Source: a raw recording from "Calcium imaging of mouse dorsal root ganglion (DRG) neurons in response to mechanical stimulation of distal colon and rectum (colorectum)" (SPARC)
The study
The authors image whole dorsal root ganglia (DRG), still connected to the mouse colorectum in warm Krebs solution, to characterise which sensory neurons respond to mechanical and chemical stimulation of the gut and where they lie.

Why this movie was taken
It is one of many recordings, not chosen for what it shows. It films the L6 DRG of a male mouse (22.8 weeks, zymosan group; the record does not explain the grouping). VGLUT2 sensory neurons express GCaMP6f, brighter when calcium rises; only a small share of them serve the colon. The file name suggests graded colorectal distension (15 to 60 mmHg); onset times are not recorded. Top: widefield fluorescence, reduced in size. Bottom: the same field, aligned, showing each spot's rise over baseline relative to its surroundings (black none, white 8%), lightly smoothed; it hides field-wide changes, and movement, focus shifts or debris can light it up; rings or crescents are probably dust. 175 frames, one in 12 of 2100, cover about 35 s (estimated), so brief events can be missed. Scale unknown.

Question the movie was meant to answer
Do any neurons in this ganglion change their calcium signal during the recording, and if so which, when and for how long?

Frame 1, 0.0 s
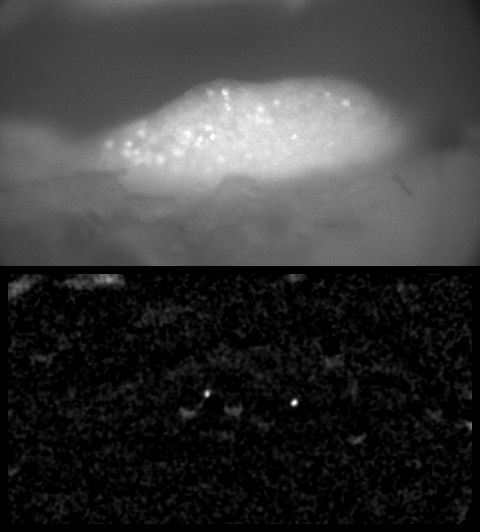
The L6 dorsal root ganglion holds the cell bodies of pseudounipolar sensory neurons, each sending one axon branch to the periphery and one to the spinal cord. At L6, a minority reach the colorectum, largely through the pelvic nerve. When the gut wall stretches, mechanosensitive channels in their endings depolarise the axon; spikes travel inward, invade the soma and open voltage-gated calcium channels, so GCaMP6f brightens. Graded distension, if the file name is right, would probe which neurons respond and at what pressure.

For now most of the ganglion is at rest. Several dozen somata stand out, mainly toward its tapered end, but steady brightness mixes GCaMP6f expression, resting calcium and depth, so it does not identify active cells. Two somata are already above their own baseline: an isolated one in mid-ganglion and one at the edge of the central cluster. Both coincide with a compact cell body in the raw image, which favours real calcium elevation over movement. They may be firing spontaneously, as some sensory neurons do, or be recovering from earlier activity; one frame cannot say whether calcium is rising or falling, nor whether the colon drives them. The fainter crescents match no soma and are probably dust.

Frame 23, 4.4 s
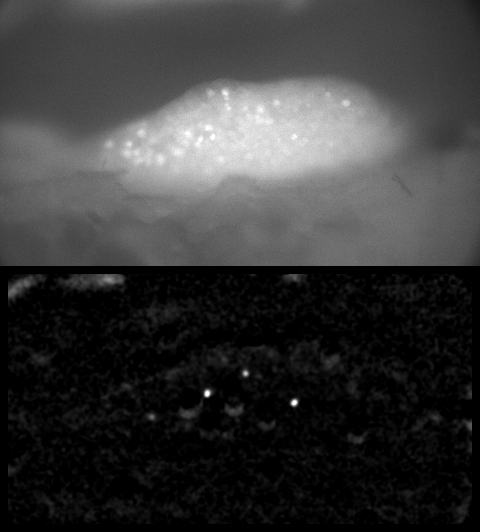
At least two sensory neurons are active on separate schedules, and others are joining. The isolated mid-ganglion soma was losing calcium at the start: it dims by 0.8 s, flickers at a lower level until about 2.2 s, then is bright again from about 2.7 s. In DRG somata, GCaMP6f usually returns to baseline within 1–2 s of a spike (PMC6513768), so this recovery probably reflects a fresh burst of spikes reopening calcium channels. The neuron at the edge of the central cluster instead brightens within the first second and stays high, which suggests continued firing.

A third neuron, between the two but nearer the upper margin, is barely above baseline at 3.0–3.6 s and clear at 4.4 s, with a small soma just emerging there in the raw image. A weaker one in the tapered end starts to rise at almost the same time, from about 3.5 s, but matches no obvious soma yet, so it is probably dim or deep and remains unconfirmed. The crescents hold steady, arguing against movement. Staggered timing could mean spontaneous firing or different stretch thresholds.

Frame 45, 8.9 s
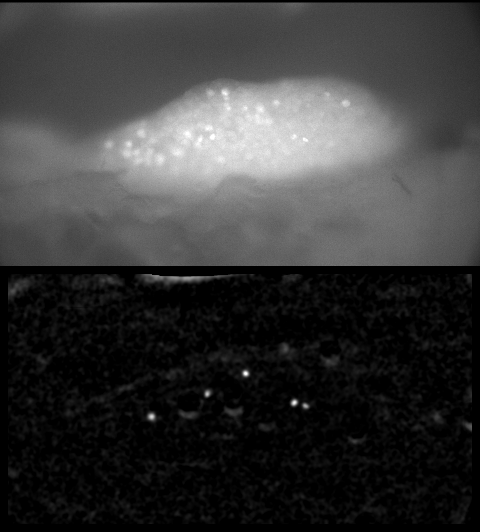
Activity is spreading to more sensory neurons while one early responder winds down. The tapered-end neuron, unconfirmed before, keeps gaining calcium until about 6.0 s and then holds near that level, so it is probably truly active. The upper-margin neuron climbs alongside it, reaching its peak by about 5.8 s and staying high, and its small soma is now distinct in the raw image. A fifth neuron, just beside the isolated mid-ganglion soma, appears faintly at about 6.0 s, wavers, and is clear by 8.1 s, with its cell body brightening too.

The neuron at the edge of the central cluster declines from about 5.5 s but remains well above baseline. That fall is slower than GCaMP6f decay alone, so its firing has probably slowed rather than stopped, perhaps through adaptation. The ganglion shifts very slightly from about 5.4 s and stays there, but so small a move would not make separate somata rise and fall independently. The fifth neuron switches on within a second of it, so a mild pull from the gut is one possible trigger; the other recruits were already rising, which leaves unrelated spontaneous firing possible.

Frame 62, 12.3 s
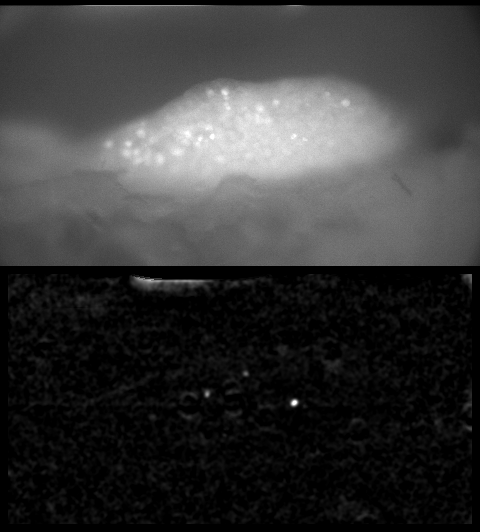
Four of the five active sensory neurons lose calcium over this interval, while the isolated mid-ganglion neuron dips and then fires up again. Its signal drops by about a third to 9.9 s and is back at its plateau by about 11 s, a notch that probably marks a brief slowing of spikes followed by a new burst. The tapered-end neuron fades from about 9.2 s and is almost at baseline by 12.3 s, some 8 s after it became clear. The mid-ganglion neuron's neighbour peaks near 9.1 s, partly recovers around 10.4 s and is faint by 12.3 s. Its soma is dimmer but still visible in the raw image, so it is quieter without being proven silent. These multi-second falls suggest that spiking tapers off while pumps and mitochondria clear somatic calcium.

The upper-margin neuron also dims, mostly after 11.5 s; the tissue shifts then and the crescents change shape, so the size of that last step is less certain. The cluster-edge neuron weakens only modestly.

The upper-margin and tapered-end neurons rose together and now decline within about a second of each other, so these two may share a drive. The mid-ganglion neuron's recovery shows that any such drive does not govern every active cell.

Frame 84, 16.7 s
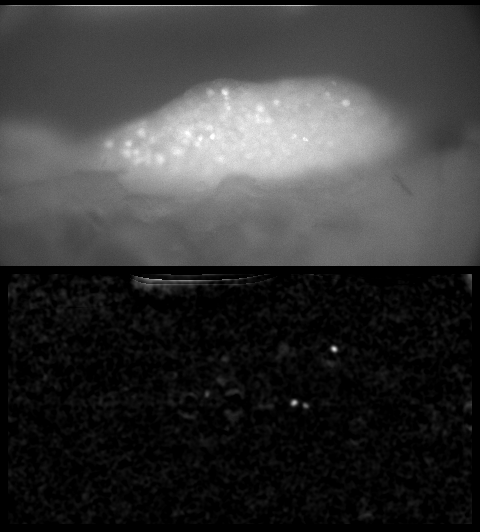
The set of active sensory neurons is changing: older responders lose calcium while a sixth neuron switches on and an earlier one fires again. The new cell, near the upper margin toward the blunt end, goes from near baseline at 15.9 s to strong at 16.7 s, and a small soma appears there in the raw image. The tissue shifts back at the end of that rise, but nearby somata do not light up and the rise begins before it, so spikes driving calcium entry are more likely than refocusing.

The mid-ganglion neuron's neighbour rebounds weakly at 12.7 s, reaches its lowest level near 14 s, then returns faintly by 15.9 s and clearly by 16.7 s, while the mid-ganglion neuron weakens from about 15 s. The cluster-edge neuron continues its slow slide, to about a quarter of its peak rise, and the upper-margin neuron is down to a trace by 13.1 s.

The ganglion sits displaced from about 12 s until 16.7 s, as if the attached gut were held stretched for several seconds, though no pressure is recorded. No cell rises at the start of that hold, and neurons both lose and gain calcium during it. That weakens the idea of one pressure change with ordered thresholds; independent bursting, or inputs from different targets, fits better. A diffuse patch after 13.1 s matches no clear soma and may be movement.

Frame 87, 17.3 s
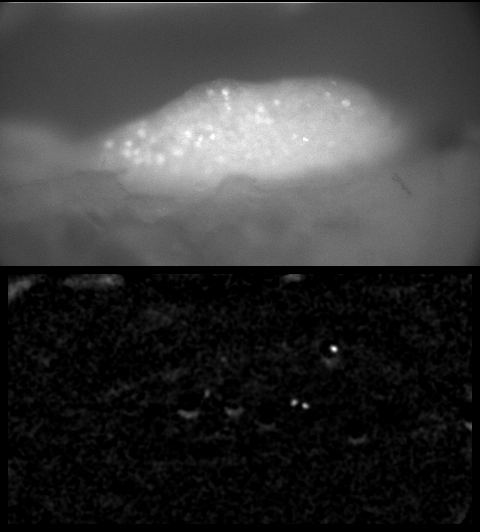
The sixth neuron sustains its new calcium rise, while the mid-ganglion pair trades places. The sixth neuron stays strong throughout, even as the tissue shifts at 16.9 s and the dust crescents change together. Its persistence through that movement supports real calcium entry over refocusing, and probably continued firing.

The mid-ganglion neuron, the long-active cell of the pair, keeps losing calcium, its soma dimming in the raw image. Its neighbour strengthens steadily and is the brighter of the two by 17.3 s, with a sharply distinct soma. Because the two cells change in opposite directions side by side, movement is an unlikely cause. Their spike rates are probably changing separately, though one exchange cannot show that either cell inhibits the other.

The cluster-edge neuron keeps only a modest residual signal. The earlier diffuse patch fades with the shift, which favours movement.

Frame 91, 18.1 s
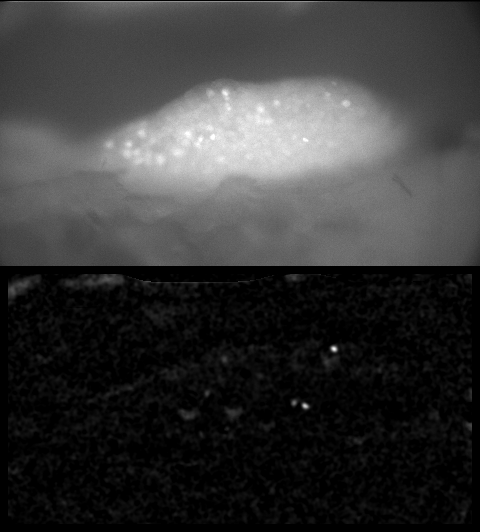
The same three sensory neurons dominate, and the main change is that the mid-ganglion neuron keeps losing calcium. Its signal weakens further between 17.3 and 18.1 s, and its soma becomes hard to pick out in the raw image, while its neighbour stays high and ends slightly stronger. The mid-ganglion neuron, raised for most of the recording until now, has probably slowed or stopped firing, leaving pumps and buffers to clear its calcium. The neighbour most likely continues to spike, so the two still look independently driven.

The sixth neuron has now held its calcium high for well over a second since switching on, and only begins to ease at 18.1 s. That favours repeated spiking over one brief burst, although GCaMP6f could smooth over short pauses.

The cluster-edge neuron keeps only its fading residue. A weak glow at a bright soma by the upper margin appears alongside faint streaks on the ganglion's edge, so movement explains it better than a new response.

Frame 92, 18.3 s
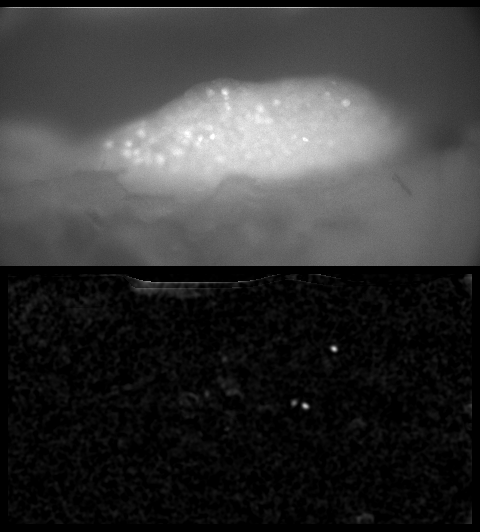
The active set does not visibly change over this fifth of a second: the sixth neuron and the mid-ganglion neuron's neighbour keep their calcium high, and the mid-ganglion neuron holds at its lower level. The tissue jumps in this step, and the dust crescents change from solid patches to thin arcs, yet all three somata keep compact signals in the same places. This supports real calcium elevation. The sixth neuron is a little dimmer again, continuing the slight easing at 18.1 s, but the change is too small to read as slower firing.

The mid-ganglion neuron's fall has at least paused. It may still be spiking at a low rate, but GCaMP6f decays too slowly for this interval to separate that from gradual clearance.

The glow at the bright upper-margin soma weakens as the streaks along the ganglion's edge largely disappear, which strengthens the movement explanation. The cluster-edge neuron retains only a trace, and no new neuron joins.

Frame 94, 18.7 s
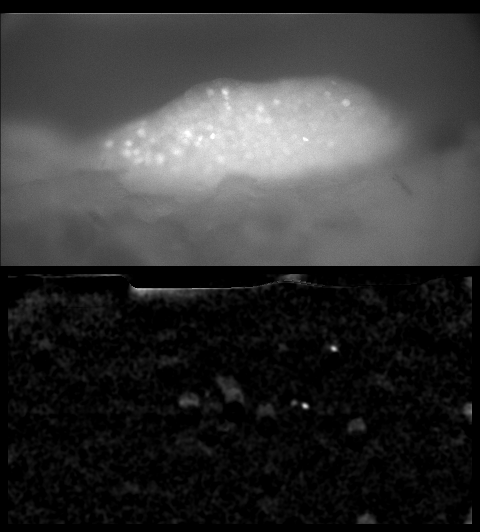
No further sensory neuron joins: the sixth neuron and the mid-ganglion neuron's neighbour keep their calcium high, while the mid-ganglion neuron resumes a slight fall. It weakens by 18.7 s, its soma almost lost against the tissue in the raw image, so its pause was probably brief. Clearance of calcium after spiking slows or stops would explain this, but the loss is small and the tissue is moving, so one short step is tentative. The neighbour gains slightly, again opposite to the cell beside it.

The whole preparation jumps further by 18.5 s and then stays displaced. The broad patches that return in mid-ganglion have dark partners beside them and match no somata, as expected of dust displaced relative to the tissue, not of calcium entry. Because the ganglion is still connected to the colorectum, gut distension might be pulling on it, and this resembles the hold that ended at 16.7 s, but nothing here shows the cause. If this movement does reflect distension, it has not visibly recruited new neurons so far.

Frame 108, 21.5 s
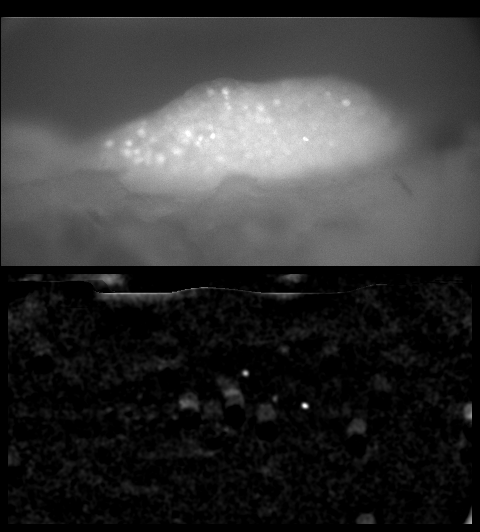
The ganglion hands activity from one sensory neuron to another: the sixth neuron falls nearly silent as the upper-margin neuron fires again. The sixth neuron loses most of its calcium between 18.7 and 19.7 s, flickers weakly near 20.2 s and is close to baseline by 21.5 s, its soma all but gone from the raw image. This fall fits GCaMP6f decay and calcium clearance after most spiking stops, ending an episode of about 5 s. The mid-ganglion neuron fades to a trace by about 20 s and is gone by 21.5 s, completing its decline, while its neighbour climbs further and stays high.

The returning signal is faint at 20.5 s, clear at 21.1 s and strong at 21.5 s, at the same small soma that was active from about 4 to 12 s, so this is the same cell beginning a second episode. Its compact rise, with nearby dust patches nearly steady, favours calcium entry during a spike train. A weaker spot between it and the mid-ganglion pair flickers near 19.3 s and reappears at the end, still unconfirmed.

The ganglion stays displaced throughout, so these cells turn over under what looks like one held pull. That fits separate bursts better than one stimulus driving them all.

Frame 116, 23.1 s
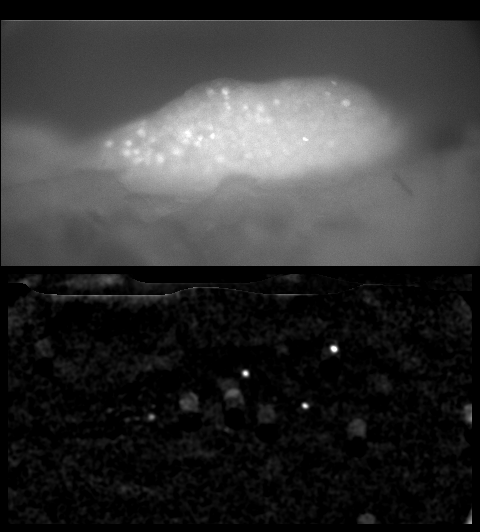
The sixth neuron switches on strongly again, near the upper margin toward the blunt end. The signal sits at the position where it quietened, so the same cell is starting a second burst after a pause of about two seconds. Its calcium is low at 21.7 s, clear by 22.1 s, strong by 22.5 s and still high at 23.1 s, with its small soma reappearing in the raw image. A rise over several tenths of a second suggests a spike train repeatedly opening calcium channels.

The upper-margin neuron and the mid-ganglion neuron's neighbour stay high, so three cells are now strongly active together. The tapered-end neuron also returns, clear by 22.3 s and slightly weaker at the end. It sits at its earlier position and follows the upper-margin neuron by about a second, much as the two rose together near 4 s, so this pair may share an input. Faint specks among the bright somata beside it suggest that drift contributes a little. The unconfirmed spot strengthens slightly to about 22.1 s, then fades.

Three cells rising within about two seconds, late in a sustained displacement, could reflect growing drive from the stretched gut. Recurrence in the same cells also fits intermittent spontaneous firing.

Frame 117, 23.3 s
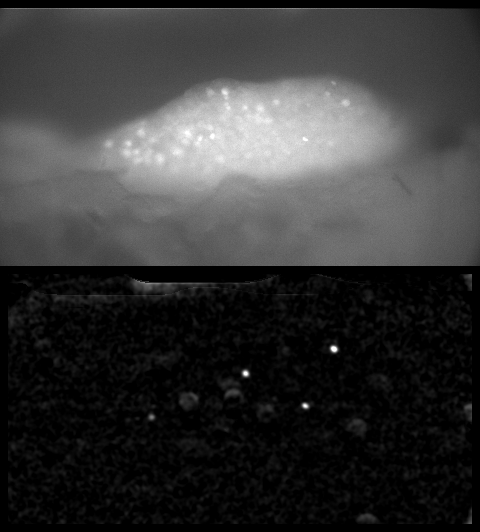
The active set does not change over this fifth of a second: the sixth neuron, the upper-margin neuron and the mid-ganglion neuron's neighbour all keep their calcium high, and no new cell joins. The interval is too short for GCaMP6f to show whether each is still spiking or has just paused.

The preparation jumps most of the way back in this step, ending a displacement held for about 5 s. It is the third such hold, after a slight one from about 5 to 10 s and a larger one from 12 to 16.7 s, and each has been bigger than the last. This laboratory's published protocol distends the colorectum in 5 s steps of rising pressure (PMC6513768), so these holds probably mark the distension steps pulling on the attached ganglion.

The dust patches shrink and lose their dark partners, yet the tapered-end neuron's compact signal stays in place at about the same strength while most of the faint specks beside it fade. A modest real calcium rise, with that neuron firing again, is now more likely than drift.

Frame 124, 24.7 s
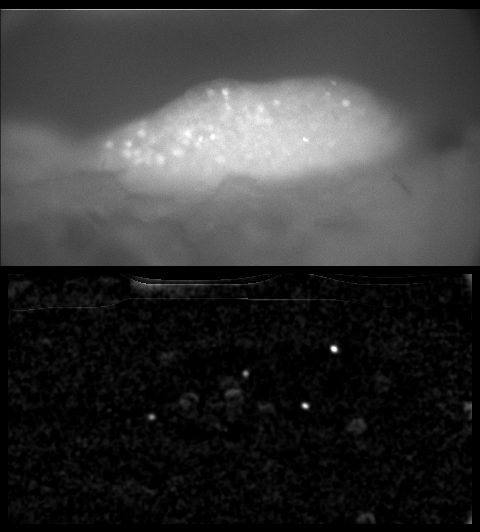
The upper-margin neuron is now winding down its second episode while the other three active sensory neurons keep their calcium raised. Its signal is strong until about 24.0 s, then falls step by step to roughly half by 24.7 s, and its small soma nearly disappears into the tissue in the raw image. It began at about 20.5 s, so strong activity has lasted around 4 s. A decline spread over most of a second fits GCaMP6f decay and calcium clearance after spiking stops or sharply slows. The fall also comes within about a second of the tissue springing back at 23.3 s, as it would if easing gut stretch removed part of its drive, but its return began well after that displacement started, so the link is loose.

The tapered-end neuron changes the other way, strengthening slightly by about 24.1 s and then holding while the dust patches reshape around it. That makes a real calcium rise, probably from low-rate firing, more convincing than drift. The sixth neuron stays near the top of the display range, which could hide modest changes, and the mid-ganglion neuron's neighbour eases only slightly.

No new cell joins. One neuron winding down while others persist again fits separate firing, though different adaptation to a shared stimulus remains possible.

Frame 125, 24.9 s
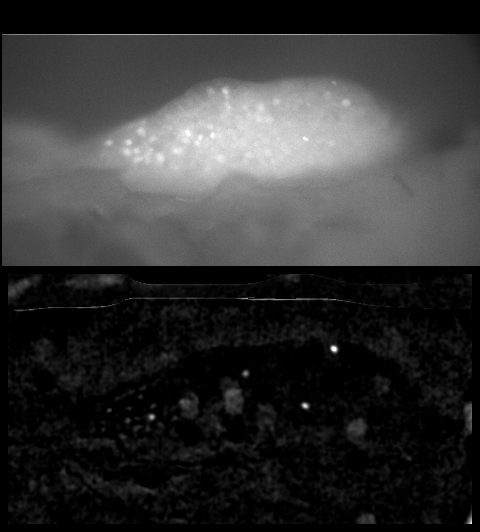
The set of active sensory neurons does not visibly change over this fifth of a second. The sixth neuron keeps its calcium high, and the mid-ganglion neuron's neighbour stays raised though slightly lower. The upper-margin neuron is only marginally weaker; GCaMP6f decays too slowly for this step to show whether it still fires.

The preparation makes its largest jump yet, about 1.5 s after the last hold ended, as a further distension step would if that reading of the earlier holds is right. The tapered end now shows many faint specks and short streaks, but this is unlikely to be a group of neurons firing together. They appear in one step with the jump, lie over or beside steadily bright somata and along the ganglion's edge, and coincide with broader, stronger dust patches. The tapered-end neuron stands well above them and was already clear before the jump, so its calcium rise still looks real, although any slight gain now may come from movement.

No neuron is convincingly recruited in this first instant, which is too short to exclude a response.

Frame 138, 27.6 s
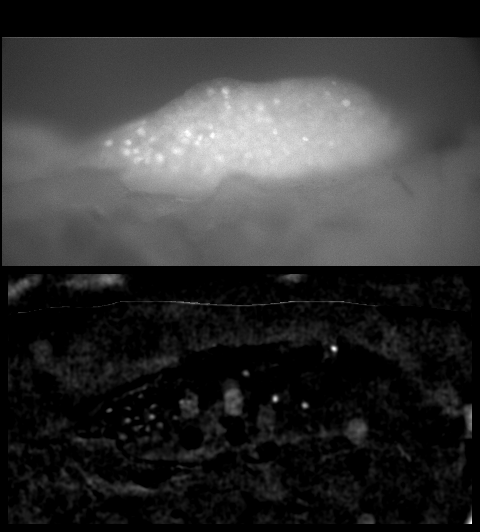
A seventh sensory neuron switches on just after the largest displacement, while several others lose calcium. The new signal, between the upper-margin neuron and the mid-ganglion pair, is barely detectable at 25.3 s, clear at 25.7 s, strong by 26.1 s and still high at 27.6 s, with a small soma appearing in the raw image. A rise over about half a second followed by a plateau suggests repeated spiking. It lies exactly where the unconfirmed spot appeared at about 21.5–22 s and apart from both cells of the pair, so that spot was probably a weaker event in this neuron. Strong activity beginning within a second of the biggest shift, after only weak activity late in the previous one, is what a high-threshold stretch-sensitive afferent might do, but one such coincidence cannot establish it.

The mid-ganglion neuron's neighbour drops to little over half its earlier level and its soma dims, so its firing has probably slowed. The upper-margin neuron lingers at a low level, and the sixth neuron weakens slightly but stays active. The tapered-end neuron sinks by about 26.2 s toward the level of the movement-related specks, then recovers a little, so weak continuing activity cannot be separated from movement. Opposite changes in different cells again argue against one drive for all.

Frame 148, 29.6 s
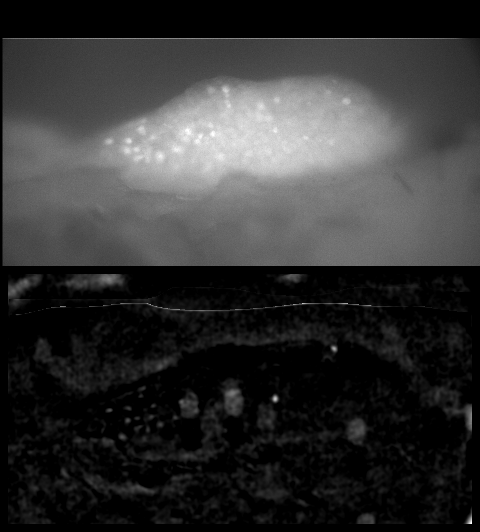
Activity is contracting to fewer sensory neurons, as the mid-ganglion neuron's neighbour ends its long second episode. Its calcium slides gently until about 28.6 s, then drops through 29.0 s to near baseline by 29.6 s; its soma is faint but still visible in the raw image, so low-rate firing is not excluded. A fall over about a second fits GCaMP6f decay and calcium clearance once spiking stops or nearly stops, closing a period of raised calcium that began near 15.5 s.

The upper-margin neuron's residual signal also disappears by about 29.2 s, and the tapered-end spot fades among the specks. The sixth neuron weakens to roughly half by about 29.3 s and then begins to recover. The seventh neuron, on since 25.7 s, stays high, so it is probably still firing.

The dust patches and the steadily bright somata barely change, so refocusing is an unlikely cause. Several cells declining together while the tissue stays displaced could mean that they adapt to a held stretch or that a shared drive is easing, but the seventh neuron's persistence and the different onsets still favour separate drives. No new cell joins.

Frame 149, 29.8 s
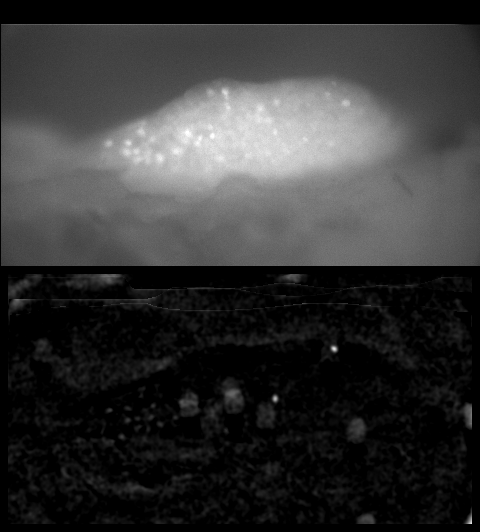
Two sensory neurons still carry the activity, and they may be starting to diverge. The sixth neuron, near the upper margin toward the blunt end, had fallen to about half and is clearly brighter at 29.8 s, so it has probably fired again and reopened calcium channels before its calcium had cleared. The seventh neuron, on since 25.7 s, is slightly weaker, and its soma is less distinct in the raw image. One step this small cannot show that its firing has slowed.

The preparation jumps back in this step, ending another displacement of about 5 s, so some of either change may be movement. The many faint specks over the bright tapered-end somata dim together as it does, which supports reading them as displacement rather than as a group of neurons firing. The sixth neuron brightens while those specks fade and a steadily bright soma near it hardly changes, which favours real calcium entry there. The mid-ganglion pair stays quiet, and no new cell joins.

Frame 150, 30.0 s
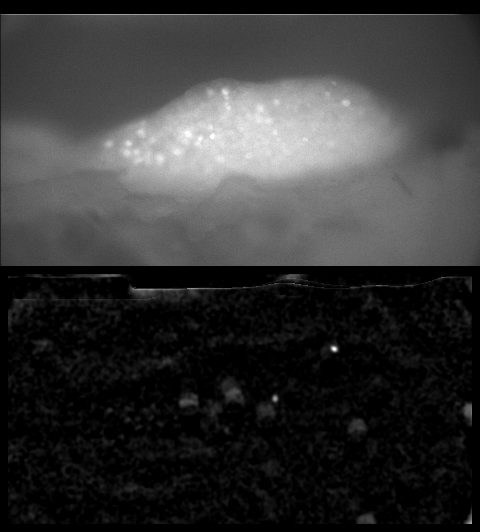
The same two sensory neurons carry the activity, and no other cell joins in this fifth of a second. The sixth neuron strengthens a little further. Its brightening has therefore outlasted another jump of the preparation, which makes renewed spiking more convincing than movement, although GCaMP6f is too slow to show whether it is still firing now.

The seventh neuron weakens slightly again and its soma is fainter in the raw image. Two small steps in the same direction hint that its firing is easing and its calcium is being cleared, just as the tissue swings back, but the loss is still close to what movement could cause.

The faint specks over the bright tapered-end somata almost vanish together as the tissue shifts back and the dust patches shrink. That supports reading them as displacement. The tapered-end neuron now keeps only a trace, so its second episode is probably over.

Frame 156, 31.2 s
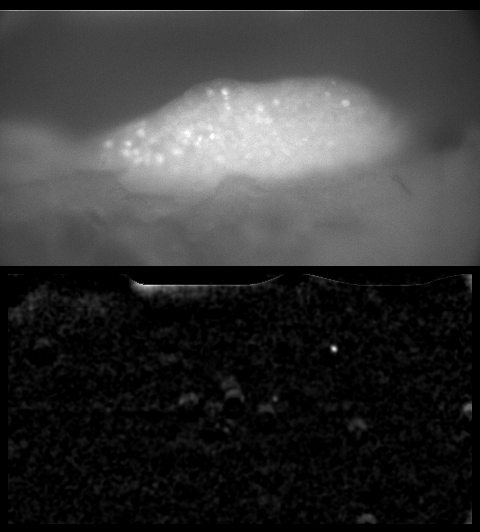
Activity is narrowing to a single strongly active sensory neuron, as the seventh neuron, on since 25.7 s, winds down. Its calcium falls progressively from 30.0 s to about a third of its plateau by 31.2 s, and its soma fades into the tissue in the raw image, so the earlier hint of easing was real. A smooth decline over a second or more fits GCaMP6f decay and calcium clearance after spiking stops or nearly stops, closing about 5 s of strong activity. The decline follows the tissue's return from its largest displacement, as it had risen just after that displacement began, so of all the active cells this one fits a stretch response best in timing.

The sixth neuron stays active, dipping by about 30.8 s and strengthening again by 31.2 s. It is therefore probably still spiking intermittently, although the presumed stretch has eased. The preparation drifts and the dust patches weaken, but drift would not readily erase one compact soma while sparing another.

Faint specks between the dust patches match no clear soma, so no new neuron is convincingly recruited.

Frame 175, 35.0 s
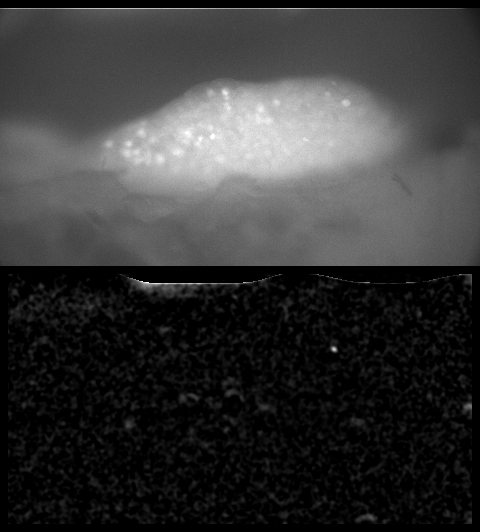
The ganglion ends the recording with the sixth neuron, near the upper margin toward the blunt end, still active. Its calcium stays high to about 33.2 s, falls to about half by 34.2 s, and is rising again at 35.0 s. This is too long for GCaMP6f decay alone, so it is probably still spiking in bursts. The seventh neuron sinks to a faint trace by about 31.8 s.

The mid-ganglion neuron's neighbour brightens briefly, peaking at 34.4 s, after almost 5 s with little activity. Its soma is still visible in the raw image at 35.0 s but its rise has nearly gone, so this was a short burst and not a sustained restart. A faint spot gathers from about 33 s beside bright tapered-end somata, away from the earlier tapered-end neuron, and may be weak activity or movement.

Overall, seven neurons showed staggered, often repeated episodes lasting seconds. Several rose or fell between the ganglion's displacements, which suggests much separate bursting; only the seventh neuron's main episode closely followed a displacement. Without a pressure record, the movie cannot establish what drives each cell or which cells serve the colon.

